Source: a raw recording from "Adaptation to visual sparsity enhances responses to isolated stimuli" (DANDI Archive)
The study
The authors use two-photon microscopy to image genetically targeted neurons of the motion-vision pathways in living, head-fixed Drosophila viewing light and dark patterns. They ask how these neurons adapt to stimulus sparsity, that is, whether contrast changes are rare and isolated or dense.

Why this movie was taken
It is one of many recordings, made across cell types and flies, and was not chosen for what it shows. L1 lamina neurons, an input to the ON (brightening) pathway, express GCaMP6f (brighter = more calcium; file genotype +;UASGC6f_L1(5a);+) in a female 2-7 days old. One optic-lobe plane; neighbouring columns of the lobe serve neighbouring points of the visual field. Top: fluorescence. Bottom: difference from each pixel's median over the clip (grey none, white brighter, black dimmer). First 59.69 s of a 15 min recording; 195 frames, each averaging 4 raw frames, about 0.31 s apart at the stated 13 frames/s (the file also carries a conflicting rate of 3). Background subtracted, smoothed, fixed contrast; no further motion or bleaching correction. Paired black and white edges may be tissue motion, faint stripes stray stimulus light. Stimulus identity and times, scale and orientation are not recorded.

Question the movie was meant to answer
Does calcium in L1 neurons change during visual stimulation, and if so where, when and in which direction?

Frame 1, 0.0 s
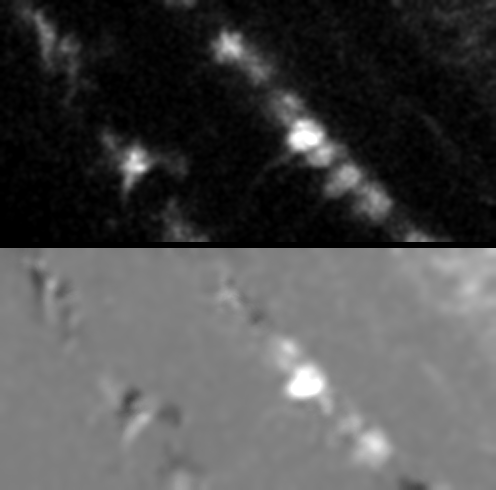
L1 neurons carry the photoreceptors' contrast signal, one cell per column, from the lamina into the medulla, where other work places their terminals in layers M1 and M5. Photoreceptors release histamine in light, which opens chloride channels and hyperpolarizes L1. Brightening should therefore lower calcium in the terminals and darkening raise it. L1 releases glutamate, and inhibitory glutamate receptors on its ON-pathway targets are thought to turn the sign back. The experiment asks how such signals adapt when contrast changes are rare or dense, with GCaMP6f reporting calcium.

The diagonal chain of swellings is probably one terminal layer, each swelling roughly one column's arbor; a faint, axon-like process reaches the brightest of them. The sparser patches on the other side may be the second layer, though I cannot tell which is which.

The columns are already in different states. One terminal holds calcium far above its clip median, its neighbour on one side and another terminal farther along are moderately raised, and others lie near their medians. Local darkening would explain this, but spontaneous activity or a startup transient is possible, since stimulus timing is unknown. The sparser patches show paired light and dark edges, more like tissue displacement than calcium change.

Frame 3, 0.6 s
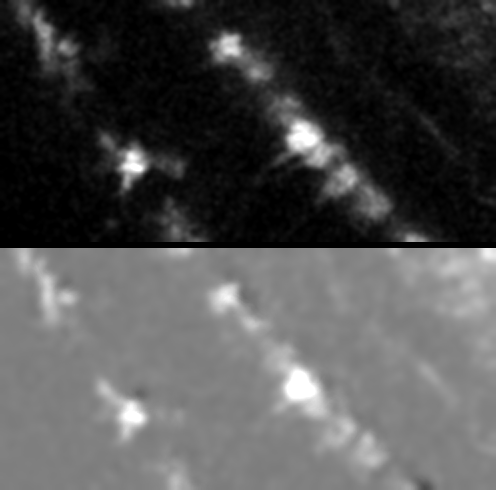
The sparser layer's L1 arbors gain calcium together: the star-shaped arbor, the elongated one and the arbor at the layer's near end each climb by about 30 to 40% of their median within 0.6 s. The terminal at the far end of the chain rises about 20%. The most active terminal stays high, and two that began moderately raised, its neighbour and one farther along the chain, slip back.

Darkening across many columns would depolarize L1 cells together and open their presynaptic calcium channels, and GCaMP6f can follow that in a few hundred milliseconds. The tissue also shifts slightly, leaving dark rims, but a sideways slip would not brighten three separate arbors at once. In two other flies of the study, the matching layer rises over the same first second of the recording. A shared visual response is therefore likely, although a startup transient common to all recordings is possible. Darkening is inferred from L1's known polarity (PMC6845231), not seen.

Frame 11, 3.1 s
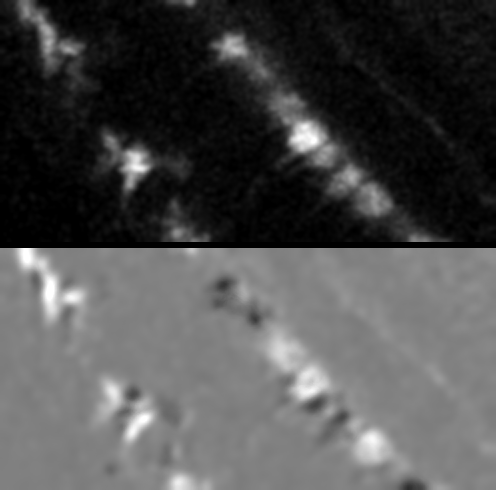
The sparser layer's L1 arbors hold their raised calcium while the chain's terminals diverge. The elongated arbor and the one at the layer's near end are still about 40% above median at 3.1 s. Sustained darkness would do that: in other work, L1 calcium keeps a luminance-dependent component after its first transient (PMC8967382). The star-shaped arbor slips from about 25% to 10% above, but dark rims split it as the arbors shift, so motion contributes.

In the chain, the most active terminal eases from about a third to a fifth above its median. The terminal next to it climbs by about 1.5 s, and one farther along the other way remains high. The end terminal's rise does not last: it is back at median by 1.5 s, flickers, then falls slightly below. Local contrast at each column could explain this mix, but different baselines, bleaching or a small depth change could too. The shared state of the sparser layer is the clearer signal.

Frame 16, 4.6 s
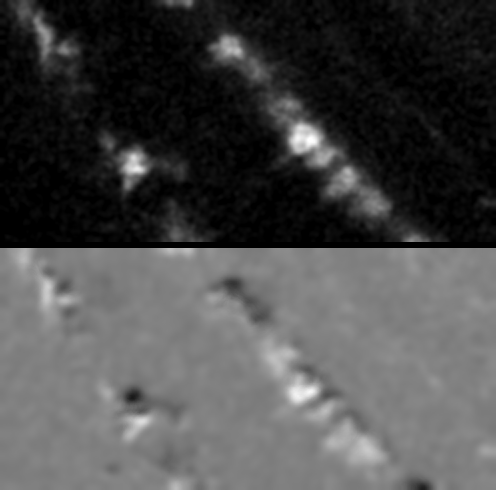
The sparser layer's L1 arbors lose calcium together in a single step of about 0.3 s between 4.0 and 4.3 s. The near-end arbor falls from about 40% above its median to under 10%, the elongated one from about a third to a sixth, and the star-shaped arbor to just below median, while its side branch loses more than half its excess.

Brightening across many columns would do this: more histamine, hyperpolarized L1 cells and less calcium entry. The matching layer falls at the same moment in two other flies, so a common stimulus is far likelier than chance movement. The thin axon-like process beyond the chain also fades, but more gradually and only afterwards, so loss of focus does not explain the step.

In the chain, the raised terminals on either side of the most active one weaken more slowly while the most active one stays high. Whether that is calcium or a slow change of depth is unclear.

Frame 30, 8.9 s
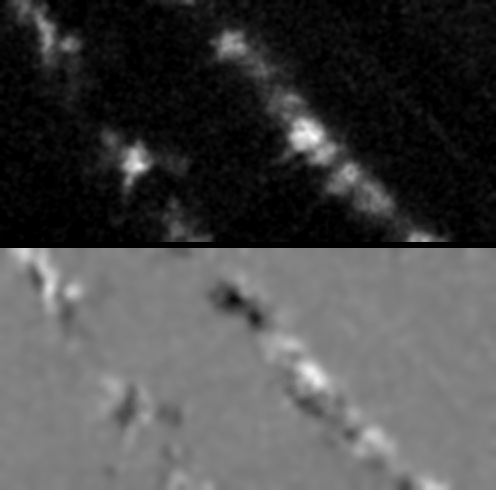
The sparser layer's L1 arbors begin to swing between high and low calcium about every 2 s. All three surge at 5.2 s, the star-shaped one to nearly 40% above median, sink by about 6.5 s, surge again at 7.4 s and are low again by 8.3 s. Alternating darkening and brightening over much of the visual field would depolarize and hyperpolarize these cells in turn. Two other flies show the same surges at the same times, which independent focus shifts could not produce, and the thin axon-like process does not brighten in step with the arbors. A shared visual response is the best reading.

Most of the chain follows only faintly. The terminal two columns from the most active one, and the stretch just inside it, slip from near median at 5.2 s to about 20 to 35% below it at 8.9 s, partly through displacement. Local hyperpolarization is possible there. The most active terminal stays slightly raised.

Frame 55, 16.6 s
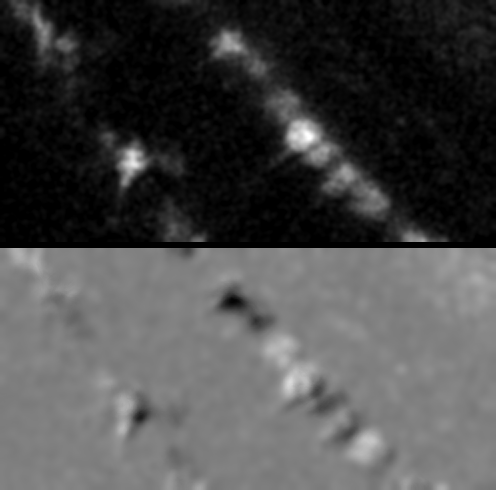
The sparser layer's L1 arbors follow a regular rhythm through these 8 s, the main event here. They surge together at about 9.5, 11.4, 13.5 and 15.4 s and fall between, low again by 16.6 s, a cycle of about 2.05 s. The star-shaped arbor swings roughly from 10% below its median to 30% above it, and the near-end arbor rises further. Periodic dark and light phases would drive L1 this way, and two other flies keep the same rhythm in phase, so it is very probably locked to the stimulus. Diffuse signal beyond the chain tends to brighten briefly as the arbors fall, the opposite phase.

The chain barely joins in: the end terminal swings by only a few per cent and the most active one hardly at all. Its uneven pattern persists, with the terminal two columns from the most active one and its inner stretch below median and others raised. Local luminance, resting calcium or tissue depth could maintain that.

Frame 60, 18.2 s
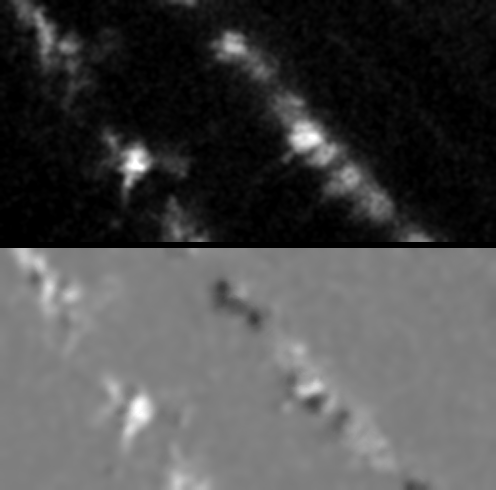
The sparser layer's L1 arbors surge once more, on the beat of their 2 s rhythm. The star-shaped arbor climbs from about 6% below its median at 16.9 s to a third above it at 17.5 s and is still about 20% above at 18.2 s. The elongated and near-end arbors rise alongside it. Shared darkening could depolarize these cells this fast, and two other flies surge at the same moment. Neither thin axon-like process sharpens with the surge, so a focus change is a poor alternative.

The chain's contrast between neighbours flattens at 18.2 s, when the tissue shifts sideways and the most active terminal breaks into light and dark edges. Allowing for that shift, its signal hardly changes, so it has not lost calcium. The low terminal two columns away recovers part of its deficit and its raised neighbours fade slightly, which may be small calcium changes or residual position.

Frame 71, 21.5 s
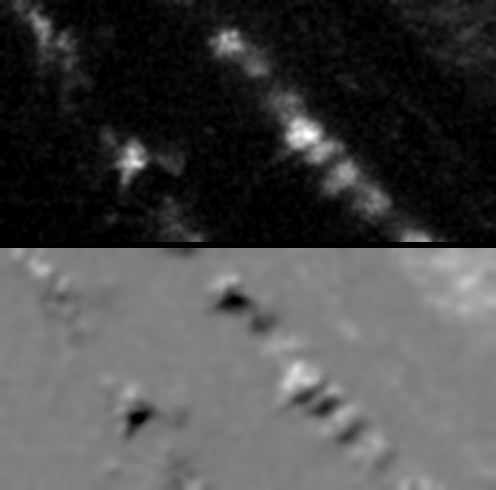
The sparser layer's L1 arbors stay above median for about 4 s after their last surge, decaying slowly, and then drop together at 21.5 s. The star-shaped arbor goes from about 5% above its median at 21.2 s to 14% below it, and the near-end arbor falls by a quarter. The 2 s rhythm has stopped. A prolonged dark period would keep L1 depolarized as its response sags, and brightening would then cut calcium entry. Two other flies show the same long plateau and the same drop, so a common stimulus is the likely cause.

Diffuse signal in previously dark tissue beyond the chain flares at the moment of the drop. It is probably labelled tissue answering with the opposite sign, though I cannot identify it.

The chain regains its uneven pattern by 18.8 s, so its flattening at 18.2 s was tissue displacement and not calcium evening out between columns. It shows no matching plateau or drop.

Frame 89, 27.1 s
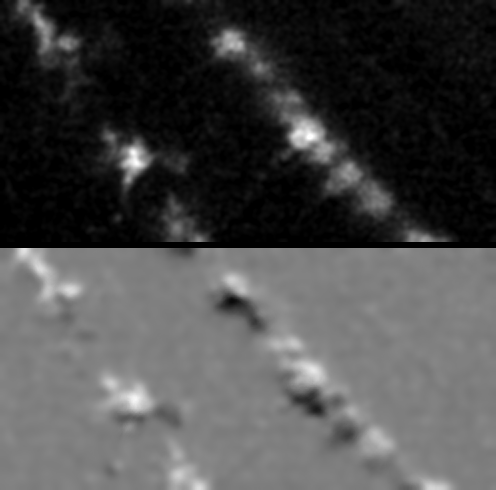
The sparser layer's L1 arbors rest near or slightly below median for about 5 s, then surge between 26.2 and 27.1 s. The near-end arbor jumps from 16% below its median to about 40% above, the elongated one to about a quarter above, and the star-shaped arbor peaks slightly earlier, at 26.8 s. Darkening would depolarize these cells together, and two other flies surge within about 0.3 s of this time, so a visual response is likely. The tissue moves as well: the chain regains strong light and dark edges at 27.1 s, and one branch of the star drops below median.

Between 21.5 and 25.2 s, the most active terminal loses the last of its excess, while the low terminal two columns away recovers only a little. These slow changes could be calcium settling, but bleaching or depth drift could also produce them. The diffuse signal beyond the chain is gone by 22.5 s.

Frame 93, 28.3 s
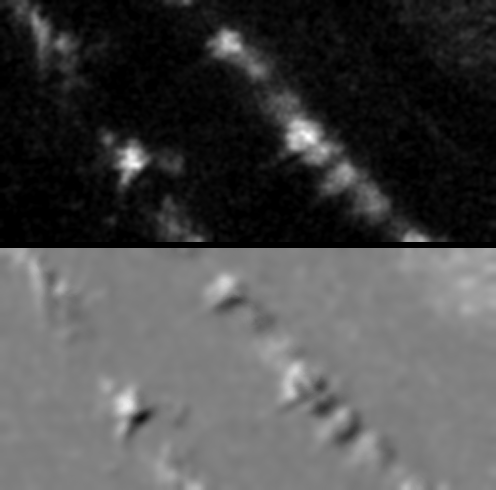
The sparser layer's L1 arbors reverse twice within a second. At 27.4 s the star-shaped and near-end arbors fall from clear excess to more than 10% below median, then by 28.0 s they and the elongated arbor are above it again, before fading. Brightening and renewed darkening could swing L1 calcium both ways at this speed, and two other flies show the same dip and second bump, so the reversal is probably stimulus-driven.

Movement accompanies it. At 28.3 s the star carries a light edge against a sharp dark one and similar pairs run along the chain, as a sideways slip would leave. The terminal two columns from the most active one loses most of its deficit, and the most active terminal breaks into mixed edges, so neither can be read as calcium here.

Diffuse signal beyond the chain returns and peaks at 28.0 s, with the second bump. Labelled tissue there may be answering the same stimulus.

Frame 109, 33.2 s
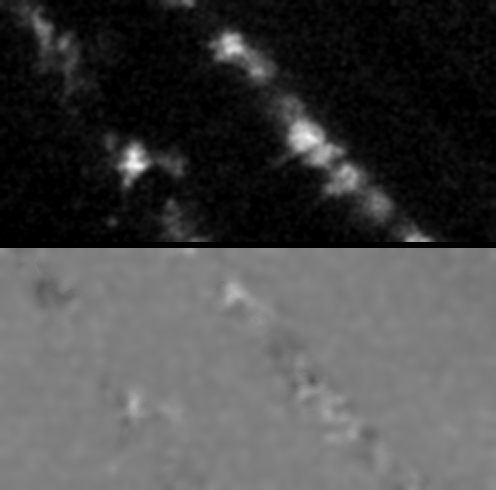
The L1 terminals return close to their usual calcium levels and stay there, with no shared response. By 29.2 s the strong light and dark edges have largely collapsed in both layers, and the diffuse signal beyond the chain has vanished. Pumps could clear calcium this fast, but edges of both signs fading together point to tissue returning to its usual position, supporting the displacement reading at 28.3 s.

What remains is small. The most active terminal no longer holds its early excess: its core dips slightly below median around 31.7 to 32.3 s inside a lighter rim, which could be mild calcium loss or defocus. The formerly low terminal two columns away keeps a modest excess, and by 33.2 s its dark rim has nearly gone, so slightly raised calcium there is possible. The star-shaped arbor stays weakly raised, while one arbor at the sparser layer's end dips. These differences barely exceed the frame-to-frame flicker, so they may reflect baseline or residual position, not visual drive.

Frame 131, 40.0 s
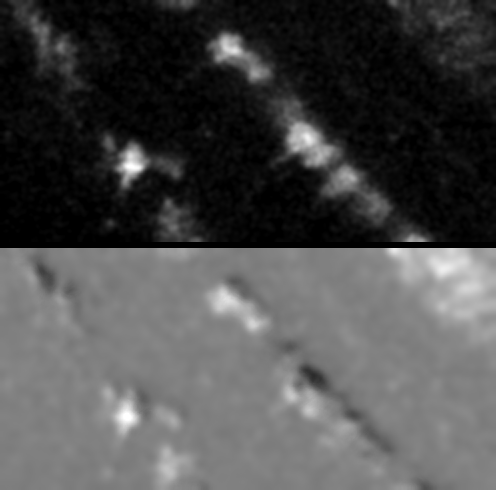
The L1 arbors of the sparser layer stay quiet for several seconds, then respond abruptly at 40.0 s. The near-end arbor jumps from about 12% below its median to nearly 40% above within 0.3 s, and the star-shaped arbor from 10% below to 17% above. The elongated arbor has not yet risen. Darkening at the first two columns would depolarize them this fast, and two other flies respond within about 0.3 s of this time, so a visual response is likely.

The lobe also moves. Around 37.8 s, light and dark stripes alternate along the chain and the star splits the same way, as a slip along the layer would produce. By 40.0 s the chain is dark along its outer side and light facing the sparser layer. A shift of that size does not explain the surge.

Diffuse signal beyond the chain builds up from about 39 s. Another fly shows it near the same time, so it probably follows the stimulus rather than this fly's own movement.

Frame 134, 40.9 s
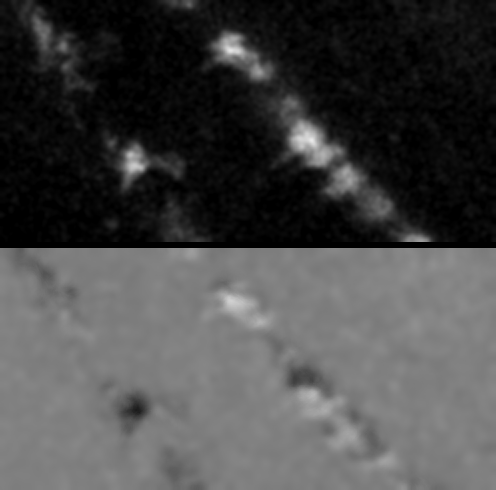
The L1 response passes along the sparser layer and ends as quickly as it began. The near-end arbor peaks at 40.0 s, the star-shaped arbor is high at 40.0 and 40.3 s, and the elongated arbor peaks at 40.3 s. Then each falls: the star's core drops from about 18% above its median to 22% below by 40.6 s and is still low at 40.9 s. Neighbouring columns serve neighbouring points in space, so a dark edge or bar crossing the visual field would depolarize them in turn. Brightening behind it would hyperpolarize L1 and stop calcium entry while pumps clear the rest.

The star keeps its place and arms, and the chain stays displaced through 40.6 s, so the star's fall is not the lobe returning to its usual position. The diffuse signal beyond the chain fades over about a second. The chain shows no matching fall: its raised pair stays high, while the edges around the most active terminal turn back along the layer.

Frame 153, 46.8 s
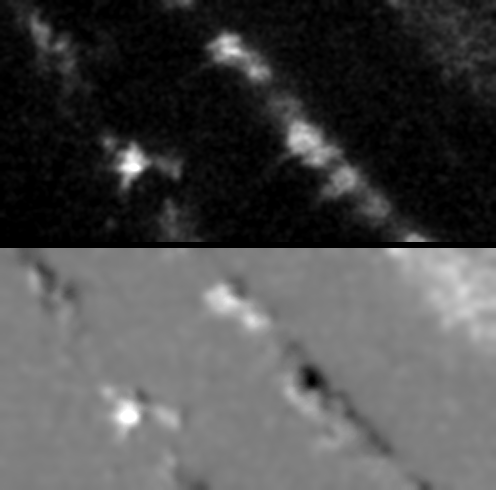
A new L1 response starts along the sparser layer after about 5 s of modestly low calcium. The near-end arbor rises first, to nearly 60% above its median at 46.5 s, while the star-shaped arbor is near median. The star then peaks at 46.8 s, about a quarter above, with the near-end arbor already back near median and the elongated one still low. A dark edge or bar crossing successive columns would depolarize them in this order, and two other flies show a similar progression, up to about 1 s later. That suggests each fly's columns view a different part of the same stimulus.

Diffuse signal reappears beyond the chain, which again turns dark along its outer side and light on the inner side. Some displacement is real, but it does not explain arbors peaking one after another.

In the quiet stretch before, the most active terminal's core stays slightly low and the raised pair slightly high. A small lasting offset in tissue position could also maintain that.

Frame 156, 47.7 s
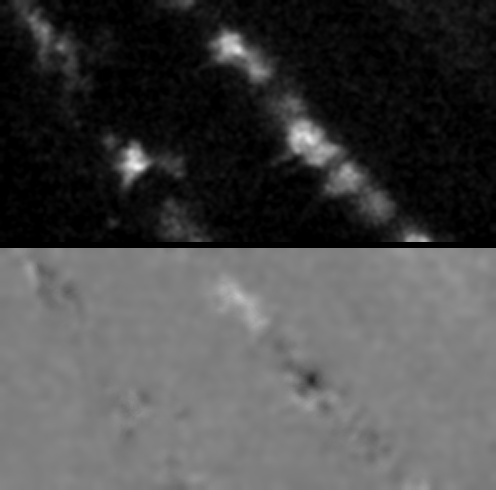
The L1 response reaches the far end of the sparser layer as it ends at the star. At 47.1 s the elongated arbor rises to about 17% above its median beside a faint extra patch, while the star-shaped arbor drops from about a quarter above to a fifth below, then recovers to median by 47.7 s. From near-end arbor to elongated arbor, the signal has taken about 0.6 s, as a moving dark feature would produce. Brightening behind it would hyperpolarize the star and cut calcium entry. Because the star was already about 14% low before this surge, the drop only slightly overshoots its earlier level, which GCaMP6f could plausibly report in one step.

The chain's edges and position barely change between 46.8 and 47.1 s, so displacement cannot account for the star's reversal. The diffuse signal persists and then fades by 47.7 s. The most active terminal's core stays slightly low and the raised pair modestly high, as before.

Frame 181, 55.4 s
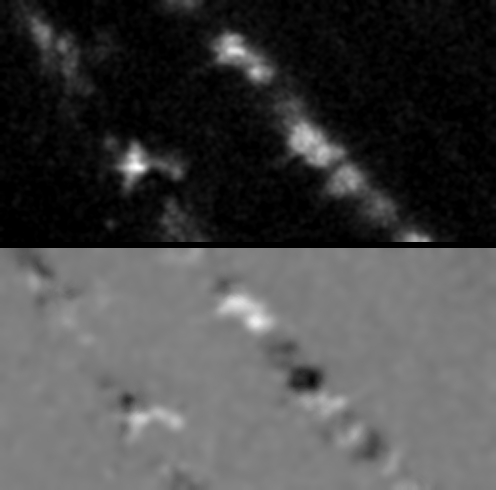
The sparser layer's L1 arbors show no clear shared response, while stretches of the chain drift in opposite directions. The most active terminal's core sinks from about 9% to 17% below its clip median over 8 s. In the raised pair, almost all the gain is in the inner member, which steps from about 15% to 50% above median between 52.0 and 53.2 s, while the outer member hardly changes.

Opposite local contrast could do this, and bleaching alone cannot raise the inner member. But the step follows a tissue movement at 51.7 s, a branch of the star and a faint patch beside the elongated arbor brighten with it, and the axon-like process beside the most active terminal fades. Parts of both layers changing together this way point to a small change of depth. A column-specific calcium change is possible but no longer the better reading.

The star splits into dark and light edges, and the pair gains a dark rim at its outer end, as a slip along the layer would produce.

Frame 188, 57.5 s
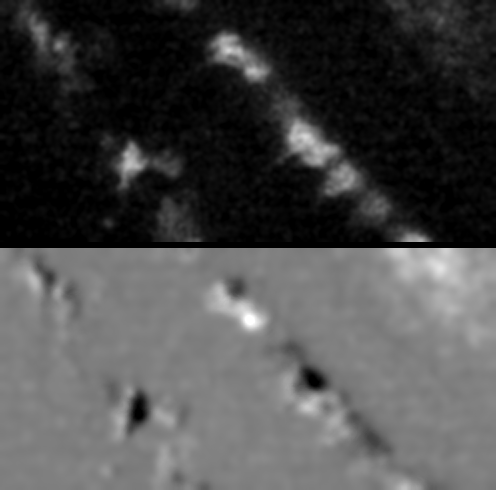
The sparser layer's L1 arbors respond one after another, from the elongated arbor at 56.6 s to the star-shaped one at 56.9 s and the near-end arbor at 57.2 s. This reverses the order at 46.5 to 47.1 s. A dark edge or bar crossing their columns the opposite way would depolarize them in this sequence, and two other flies show the same reversal near this time. That is strong support for a visual response travelling across columns, and hard to explain by tissue tilting through the focal plane.

By 57.5 s the star's core has fallen to about 18% below its median with a thin light edge, as brightening behind the feature would cause. Diffuse signal beyond the chain appears from 56.9 s and grows, and the chain turns dark along its outer side, so some displacement accompanies the stimulus.

The most active terminal's core stays low and the raised pair mostly high, though the pair's outer member loses excess at the end.

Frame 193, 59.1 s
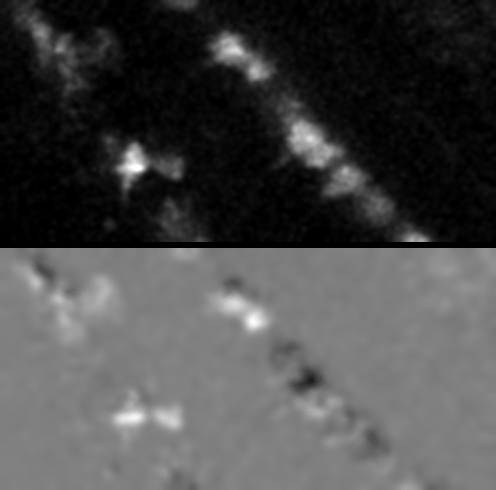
The sparser layer's L1 arbors rise together at 58.2 s. The star-shaped arbor goes from about 7% below its median at 57.8 s to 27% above and keeps a weaker excess through 59.1 s. The near-end arbor jumps from 30% below to about 20% above, and the elongated one edges up. Darkening over much of the visual field would depolarize them at once, and two other flies rise at the same time, unlike the staggered sequence just before. A shared visual response is likely.

The diffuse signal beyond the chain peaks at 57.8 s and fades as the arbors rise. A patch beside the elongated arbor brightens and stays; it may be another labelled arbor responding, or tissue brought in by the slow depth change.

As the chain's outer dark edge weakens, the most active terminal's core stays low and the raised pair high. These opposite levels show no step at 58.2 s to match the sparser layer.

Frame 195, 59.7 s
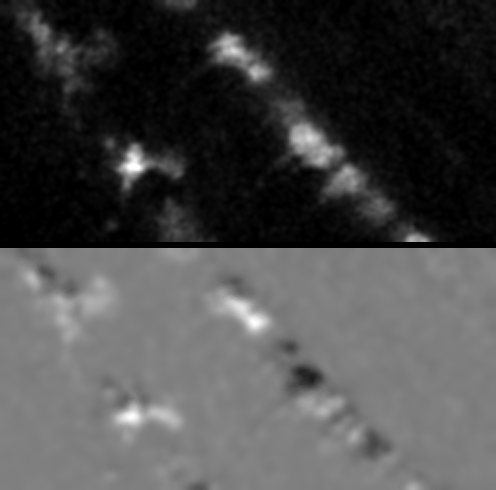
The sparser layer's L1 arbors end the clip without another step, while the chain keeps its opposite levels. The star-shaped arbor and its side branch stay above median, as persistent darkness could maintain, although the star's excess changes shape from frame to frame and gains a dark rim through small movements. The most active terminal's core stays about an eighth below its median with no real further fall, and the raised pair stays high as the last diffuse signal disappears. Light patches beside the core and the pair's dark outer rim show residual slip.

Overall, this minute holds a clear shared response in the sparser layer: a rhythm of about 2 s until 17.5 s, later shared steps, and brief waves that cross its columns in either direction. Matching timing in other flies ties these to a common stimulus. The chain's slow differences are much less certain, since depth drift could produce them. Stimulus times would confirm which steps were dark and which light.

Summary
L1 neurons carry photoreceptor contrast signals into the medulla. Histamine released in light hyperpolarizes them, so their terminal calcium falls with brightening and rises with darkening (PMC6845231). GCaMP6f shows a chain of terminals, probably one synaptic layer, and sparser arbors that may be the second.

The sparser arbors respond clearly. They rise in the first second, stay high until 4.0 s and drop at 4.3 s. They then surge about every 2.05 s (5.2, 7.4, 9.5, 11.4, 13.5, 15.4, 17.5 s), stay raised for about 4 s and fall together at 21.5 s. They are mostly quiet afterwards, with shared changes near 27 to 28 s and at 58.2 s. Brief waves also pass from arbor to arbor near 40 s, at 46.5 to 47.1 s and, in reverse order, at 56.6 to 57.2 s.

The chain barely follows this rhythm. Its terminals drift slowly: the most active one falls from about a third above its median to about an eighth below, while a stretch two columns away rises. Bleaching and slow depth drift could account for much of this. Small tissue displacements produce many of the paired edges.

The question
Yes: calcium changes in the sparser layer's L1 arbors, very probably with the visual stimulus. The best evidence is timing. L1 arbors in the matching layer of two other flies follow the same course with no delay (correlations about 0.8 over the first 18 s, and weaker but still in step later). Tissue movement in one fly cannot explain that, and measured displacement accounts for little of the arbors' early swings. Rises and falls are both seen: the star-shaped arbor swings from about 10% below its median to over 30% above. The rises are probably darkening and the falls brightening, but this is inferred from L1's known polarity, because stimulus times are not recorded. The chain shows at most a few per cent of rhythmic change, and its slow opposite trends cannot be assigned to vision.

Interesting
1. Brief responses cross the sparser arbors in about 0.6 s, in one order at 46.5 to 47.1 s and in the reverse order at 56.6 to 57.2 s. Two other flies show both orders. This looks like a dark edge or bar moving across the columns' receptive fields in opposite directions. Confidence is fairly high; the stimulus log, or mapping each column's receptive field, would test it.

2. The two putative layers differ strongly: the sparser arbors swing by tens of per cent while most of the chain changes little. If they belong to the same cells, L1 may regulate calcium separately in each, or the chain's high resting signal may mask its changes. Other work finds L1 visual responses in both M1 and M5 (PMC6845231), so this needs care. Labelling single L1 cells and imaging both terminals under a known flash would decide.

3. Diffuse signal beyond the chain flares at 21.5, 28.0, 40.0, 46.8 and 57.8 s and tends to brighten as the arbors fall in the early rhythm. It recurs at similar times in another fly and keeps some fixed fine structure, so it is probably labelled tissue with a stimulus-locked signal rather than the lobe moving in depth. Its identity is unknown. Imaging that region directly, with a calcium-insensitive red marker, would show whether it is a neural response or stray light.

